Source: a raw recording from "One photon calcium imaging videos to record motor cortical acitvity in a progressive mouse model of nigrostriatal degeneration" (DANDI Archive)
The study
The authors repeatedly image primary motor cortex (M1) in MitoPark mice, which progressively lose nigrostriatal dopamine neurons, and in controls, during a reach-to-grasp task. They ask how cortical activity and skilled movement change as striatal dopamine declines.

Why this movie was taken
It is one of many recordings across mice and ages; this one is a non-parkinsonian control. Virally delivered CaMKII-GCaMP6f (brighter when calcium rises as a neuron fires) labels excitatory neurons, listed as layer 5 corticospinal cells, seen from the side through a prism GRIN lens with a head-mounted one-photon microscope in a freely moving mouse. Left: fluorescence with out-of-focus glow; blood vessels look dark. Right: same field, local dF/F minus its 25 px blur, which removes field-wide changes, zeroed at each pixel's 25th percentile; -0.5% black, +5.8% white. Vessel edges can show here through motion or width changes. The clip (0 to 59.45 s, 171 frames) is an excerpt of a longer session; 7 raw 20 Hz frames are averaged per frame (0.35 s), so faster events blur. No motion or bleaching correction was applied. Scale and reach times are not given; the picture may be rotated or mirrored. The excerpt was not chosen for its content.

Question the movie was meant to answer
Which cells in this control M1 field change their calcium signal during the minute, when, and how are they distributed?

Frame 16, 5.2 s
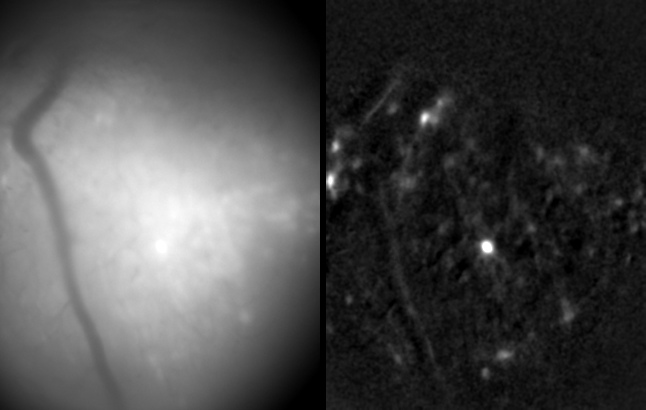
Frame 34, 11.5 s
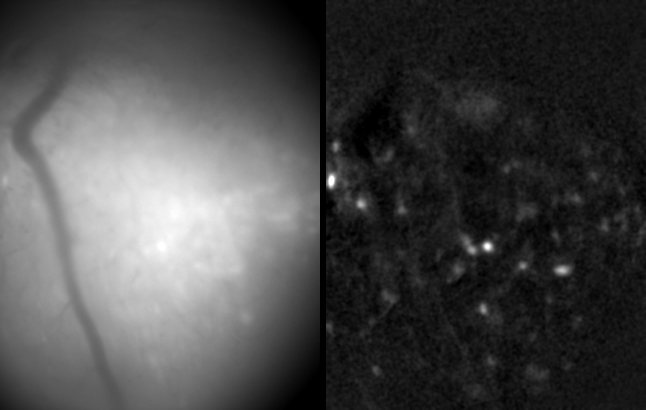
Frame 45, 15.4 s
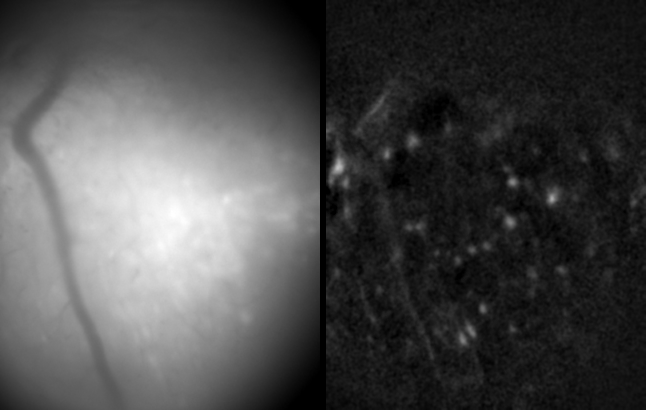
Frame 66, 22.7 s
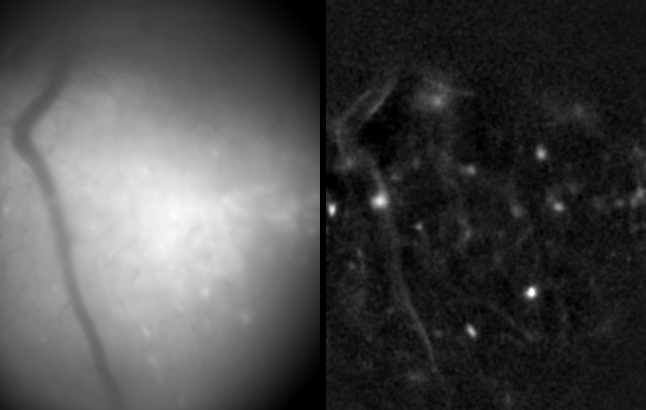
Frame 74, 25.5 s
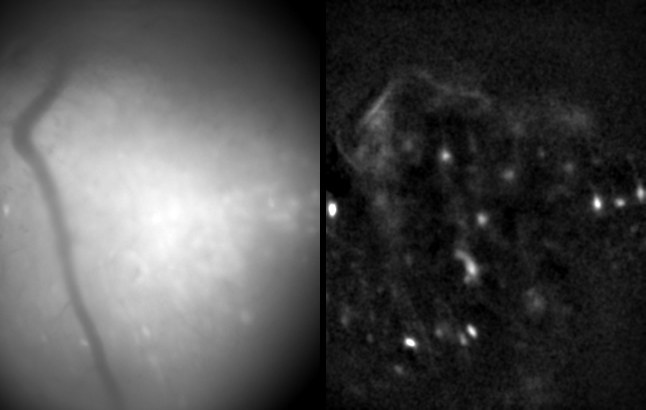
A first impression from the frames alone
Several of the longest calcium plateaus share one small site, and adjacent cells hold them at different times. In the frames, a soma at this edge is bright at every sampled time from about 4.9 to 13.3 s. Its neighbour below is then bright from about 18.5 to 35 s. The upper one rejoins near 31 s, and both are high from about 39 to 48 s. A third cell just above them is bright near 5-10 s, at 35.7 s and at 47.6 s. The notes follow mainly the lower cell, but the upper one has its own plateau of about eight seconds. GCaMP6f decays far sooner after a single burst, so repeated firing is needed. Inference: a local subgroup with persistent drive or distinct intrinsic properties. Two ordinary explanations compete: out-of-focus glow is weaker here, which inflates dF/F, and cells cut by the field edge may change signal when the tissue shifts.

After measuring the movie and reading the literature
Neighbouring motor cortex cells glow long at different times
At one edge of a mouse motor cortex recording, three neighbouring signal sources stay bright for about nine to seventeen seconds; these are runs of overlapping bursts, the 'upper cell' is really two sources, and similar long glows occur in all five other movies, so there is no firm sign of a special local group.

What cannot be decided comes first: there is no full session, no reach timing and no 20 Hz trace here, so the cause of these long episodes is untested. The claim of a local group also fails most of its spatial tests.

Most calcium transients in this motor cortex field halve within about a second. A few cells stay bright far longer, and several lie at one field edge beyond a large vessel. The episodes are real: with local background removed, the lower cell is silent until 18 s and then elevated for 17.5 s. Tissue moved at most 0.2 pixel, and duration does not follow glow.

The upper 'soma' is two overlapping sources about 3.5 pixels apart. The inner carries the 5-14 s episode, the outer, cut by the edge, the 31 s event, and the apparent later plateau is a handover between them. Both footprints leave 5% of variance unexplained, either alone 38-50%. Poor separation of overlapping cells by simple regions is known (PMC5871355).

The lower cell's plateau is a train of separate peaks. In simulation a single burst, even with a 5 s time constant, gives a run below 5 s, so repeated input is a reasonable inference. Slow decay adds to it: these cells often take 1.4-3 s to halve, and prolonged indicator expression can widen transients (PMC9699699).

Is the site special? Four of the 7 cells with the longest own-peak runs (of 80) are here, as are all 3 with runs of at least 13 s. Against a module, scans give p near 0.15 at seven of nine thresholds, although two low thresholds give 0.001 and 0.013. Removing each cell's decay leaves no clustering (p 0.71 and 0.73), yet the inner upper and lower cells remain the two most active of 80, and the outer one has the longest input epoch. Runs of at least 13 s occur in 17 of 313 cells across all five other movies. Alternation of the lower and inner upper cells is within chance (p 0.23). A one-minute excerpt could create the concentration; frame averaging can smooth the trains but not create nine-second runs.

One lead remains. At 14 weeks, the matching location holds one of the two longest-lasting of 78 cells, and maps aligned without that cell predict its place within about two pixels. It is one cell in one mouse.

The nearest paper opened, the source preprint PMC13252005, reports event rates, areas and reach modulation; the passages read do not analyse duration or position. In macaque motor cortex, coactivity was unrelated to distance (PMC12192352). I file this as ordinary heterogeneity.

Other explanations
1. Local subgroup with persistent drive or distinct properties (about 0.12). For: the 'against' list above. Against: unshared timing (Ua-Ub r 0.06, lower-Ua -0.20; but lower-Ub +0.41); most scans not significant, and p 0.71-0.73 with decay removed.

2. Indicator effect: strong or prolonged GCaMP expression slows transients (about 0.4 as a contributor, overlapping the best explanation). For: slow decay in the longest cells; 14-week decays of 2.45-3.5 s at the same site; PMC9699699 reports wider transients with prolonged GCaMP6m. Against: with decay removed, active fraction is still top ranked; decay vs amplitude weak (rho 0.21, p 0.07).

3. Weak glow inflating dF/F (below 0.05 as cause of duration). Against: no glow-duration relation; raw-unit ranks hold.

4. Motion at the edge (below 0.05). Against: shifts at most 0.2 px, stable neighbour centroid.

5. Overlap: shown for the upper soma. For the lower cell a hidden source at the same position in depth is not excluded.

6. Post hoc choice of site: one minute, 80 cells. The edge effect was not significant in the four other movies that could be tested (p 0.18-0.74).

7. Processing and excerpting. The 0.35 s averaging can fuse faster bursts and smooth a train, but adds little to runs of 9 s. The 8-bit display clips the right panel (left used instead). The 25 px blur subtraction affects only the right panel; left-panel traces agree. A one-minute excerpt cuts off longer episodes and makes rankings unstable, so it could have produced the apparent concentration, not the episodes.

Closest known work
Nearest: PMC13252005 (opened in part; source preprint). Same preparation, dataset and cell classes; reports heterogeneous CSp activity and some cells followed for weeks. Differs: no duration or local-position analysis in the passages read. Left as new: only this description of long episodes at one site and of a long-episode cell at the matching site at 14 and 16 weeks.

PMC12192352 (opened by keyword; macaque SMA and M1, GCaMP6f, lens with prism): coactivity and sequence membership unrelated to distance. Differs: species; coactivity, not duration.

PMC5871355 (opened by keyword; CNMF-E): ROI analysis does not effectively demix overlapping neurons; the problem behind the merged upper soma.

PMC9699699 (opened by keyword; GCaMP-X): prolonged GCaMP6m expression gives wider transients, strongest in culture. Differs: indicator, area, preparation.

PMC13331482 (search summary only, not opened): intermingled subpopulations in mouse sensorimotor cortex; layer 2/3, two-photon.

PMC11630621 (search summary only, not opened): cholinergic plateau potentials and persistent firing in rat prefrontal slices; a possible mechanism, untested here.

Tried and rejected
Motion, repeated frames and weak glow as causes. Single-cell reading of the upper soma. Consistent clustering across movies: not found. Alternation of lower and inner upper cell: not beyond chance. Clustering after removing decay: not found. My first draft compared maximum own-peak runs between movies with weak cells included; a check replaces this with like-for-like counts of cells with peaks above 3%. A check stopped with an error at the last movie's edge test (no edge cells) after printing the rest; alignment was redone in checks. Not testable: full session, other ages beyond 14 weeks, 20 Hz kinetics, reach timing, CSp label of these cells.

